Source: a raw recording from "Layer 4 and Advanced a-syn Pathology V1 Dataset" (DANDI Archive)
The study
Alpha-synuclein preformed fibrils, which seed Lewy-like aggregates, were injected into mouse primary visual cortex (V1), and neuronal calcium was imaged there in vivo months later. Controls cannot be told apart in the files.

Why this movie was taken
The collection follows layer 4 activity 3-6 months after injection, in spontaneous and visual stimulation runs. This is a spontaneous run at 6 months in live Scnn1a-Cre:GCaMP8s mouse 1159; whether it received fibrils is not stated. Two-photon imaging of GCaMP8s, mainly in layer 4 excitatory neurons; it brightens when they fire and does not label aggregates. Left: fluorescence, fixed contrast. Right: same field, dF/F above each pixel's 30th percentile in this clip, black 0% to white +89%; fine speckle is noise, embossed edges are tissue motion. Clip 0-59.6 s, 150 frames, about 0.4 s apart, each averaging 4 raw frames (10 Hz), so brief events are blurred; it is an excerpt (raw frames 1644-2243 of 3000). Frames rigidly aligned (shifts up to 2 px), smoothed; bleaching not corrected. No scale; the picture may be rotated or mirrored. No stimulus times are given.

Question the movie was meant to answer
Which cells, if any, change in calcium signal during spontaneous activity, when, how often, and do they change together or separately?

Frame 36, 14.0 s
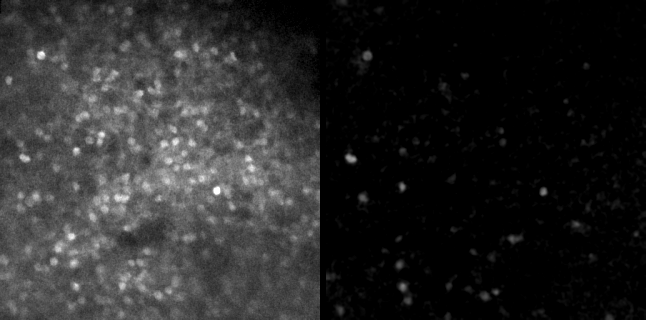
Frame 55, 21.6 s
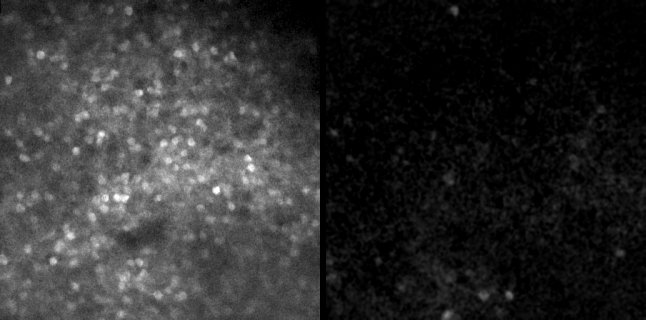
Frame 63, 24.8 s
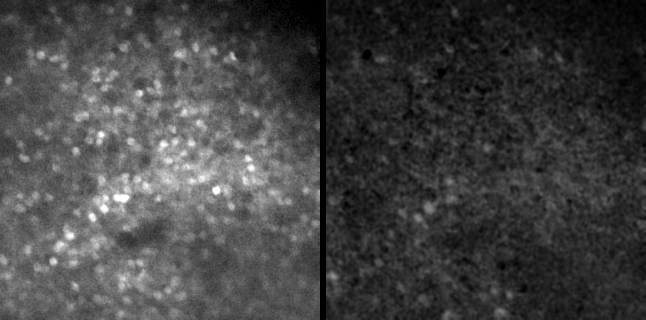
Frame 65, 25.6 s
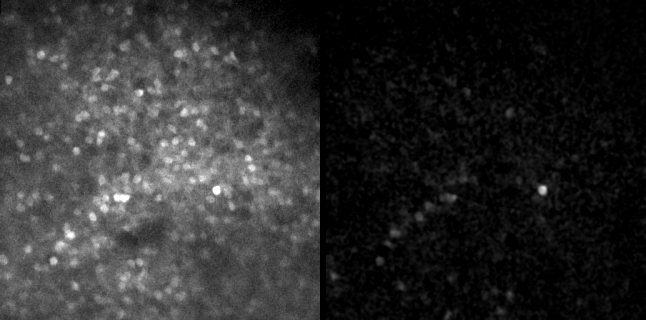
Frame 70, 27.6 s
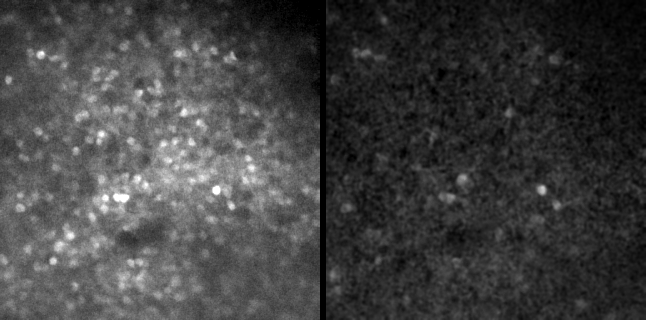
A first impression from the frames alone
A trio of separated left-side neurons appears together in two episodes about 32-34 s apart. Seen: at 13.6 s the upper-left, left-side and far-left cells stand out together, and all are weak by 15.2 s. The same three positions are raised together again by 45.6 s and remain so through 47.6-50.8 s, the upper-left and left-side cells much more strongly. The notes describe each cell but not the repeated combination. Known: spontaneous cortical activity can reuse groups of co-active neurons. Inference: this may be a small ensemble with common input or recurrent links. Limits: there are only two episodes, both near tissue motion. The far-left cell also fires without the other two (17-21 and 59.6 s), and the second episode builds in steps rather than at once.

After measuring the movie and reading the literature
Three separated neurons overlap twice, possibly by chance
Three separated brain cells were bright together strongly once and only marginally an earlier time, each starting at its own moment, and a one-minute excerpt cannot show whether they form a group.

The tests that would decide this, recurrence over all 3000 raw frames and shared tuning in stimulation runs, could not be run. The cells were not found in 2 of 2 same-mouse movies opened, where registration failed although controls worked.

The movie shows spontaneous calcium activity, mainly of layer 4 cells, in the visual cortex of a mouse of unknown injection status. The claim is that three separated left-side neurons light up together twice and may form an ensemble.

Seen: the bright periods are real, but all three are clearly raised together in only 1 of 2 episodes. At 13.6 s the upper-left cell reaches 36% and the far-left 64%, while the third reaches 24% from 12-15%, above 20% for one frame. That frame follows a small tissue jump and is lost under one motion criterion. A brighter left-side cell then is another neuron, 38 px below, silent later. The overlap at 44.8-52.0 s is strong and survives motion exclusion. It is an overlap of long bouts starting at 38.0, 41.6 and 44.8 s. None of 8 upper-left rises falls within one frame of a rise in the third cell.

Tested alone, the trio beats circular shifts (p 0.003-0.005), and jitter of +-4.8 or +-10 s (p 0.04, 0.013) but not +-2 s (p 0.12). These values ignore that the trio was picked after the fact. Among 88 active cells, 14 trios overlap at two times for as long; shuffled fields average 6.4, 95% contain at least one, and 14 or more has p 0.0975. The trio's excess over its own expectation is matched in 49% of shuffles.

Against pure chance, the field as a whole has more two-time trios than shuffles (843 against 302, p 0.0125), so some shared modulation exists. Removing the population mean barely changes the trio's correlations, so it is not shown to explain them. Without locomotion or pupil data, the cause is untested.

My reading is chance overlap of slow bouts (about 65%), then shared state (25%), a true ensemble (6%) and artefact (4%). Four-frame averaging hides order below 0.4 s but does not create seconds-long bouts; the one-minute excerpt could make two overlaps look like a pattern.

No source paper was found. Recurring spontaneous ensembles in mouse visual cortex are established in layer 2/3 with far longer data (PMC8376248, opened). Nothing new is left standing here, and nothing can be said about synuclein.

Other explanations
1) Shared population or arousal state raising many cells (about 25%). For: the field-wide excess above (p 0.0125); many active ROIs near 12-13, 40-44 and 48-49 s; clustered rises, up to 19 cells in one frame; triple overlap commoner in motion-flagged frames. Against: trio correlations stay 0.68, 0.28, 0.25 after removing the population mean, whose own correlation with the cells is 0.31, 0.05, 0.12. No locomotion or pupil record, so cause untested.
2) A small ensemble with common input or recurrent links (about 6%). For: single-trio and jitter p values; UL-B1 r 0.66. Against: 175 of 3828 pairs (4.6%) reach that r; staggered starts; 0 of 8 UL rises within one frame of a B1 rise; B1 weak in episode 1.
3) Motion or neuropil artefact for the whole pattern (about 4%). For: embossing and a 0.6 px jump at frame 35. Against: realignment and neuropil factor 1.0 leave the traces; episode 2 survives motion exclusion. For episode 1 alone, exaggeration by motion cannot be excluded.
4) Mistaken identity: B2 read as B1 in episode 1. Which cell the first reader meant cannot be told.

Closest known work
Nearest: PMC8376248 (opened, passages read). Same: two-photon spontaneous activity in mouse visual cortex, recurring co-active ensembles, tested against circular shifts. Differs: layer 2/3, 5 min sessions, many cells and days; 2.8 stable ensembles against 0.8 after shuffling. Left as new here: nothing demonstrated; layer 4 and this trio would be the only difference.
PMC8643497 (opened, passages read): calcium imaging after alpha-synuclein fibrils, but striatal injection, somatosensory layer 2/3, 9 months; pair correlations unchanged at rest, raised during whisking.
PMC4338011 (opened, passages read): V1 layer 2/3 spontaneous pair correlations, higher under anaesthesia.
PMC11785254 (opened, one passage read): spiking coherence in motor cortex after fibrils.
PMC10774145 (not opened, abstract opening): recurrent effects of stimulated V1 ensembles.

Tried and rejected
Motion as the whole cause: episode 2 survives; episode 1 does not survive the jump criterion. Neuropil bleed: factor 1.0 gives similar traces. B2 in place of B1: triple overlap only in frames 35-37. Single-trio p as proof: rejected because 95% of shuffled fields hold a trio as long-lasting. Half-clip tests: frames 1-75, 1 overlap frame, p 0.02; frames 76-150, 17 frames, p 0.09, so neither half decides. Finding the same cells in same-mouse movies: registration failed while controls worked. The first script failed on a missing module.
Data limits: 600 of 3000 raw frames, averaged by four, so order within 0.4 s is lost and rare or frequent recurrence cannot be judged; contrast conversion is approximate. Averaging cannot create bouts seconds long, but the excerpt can make two overlaps look special.

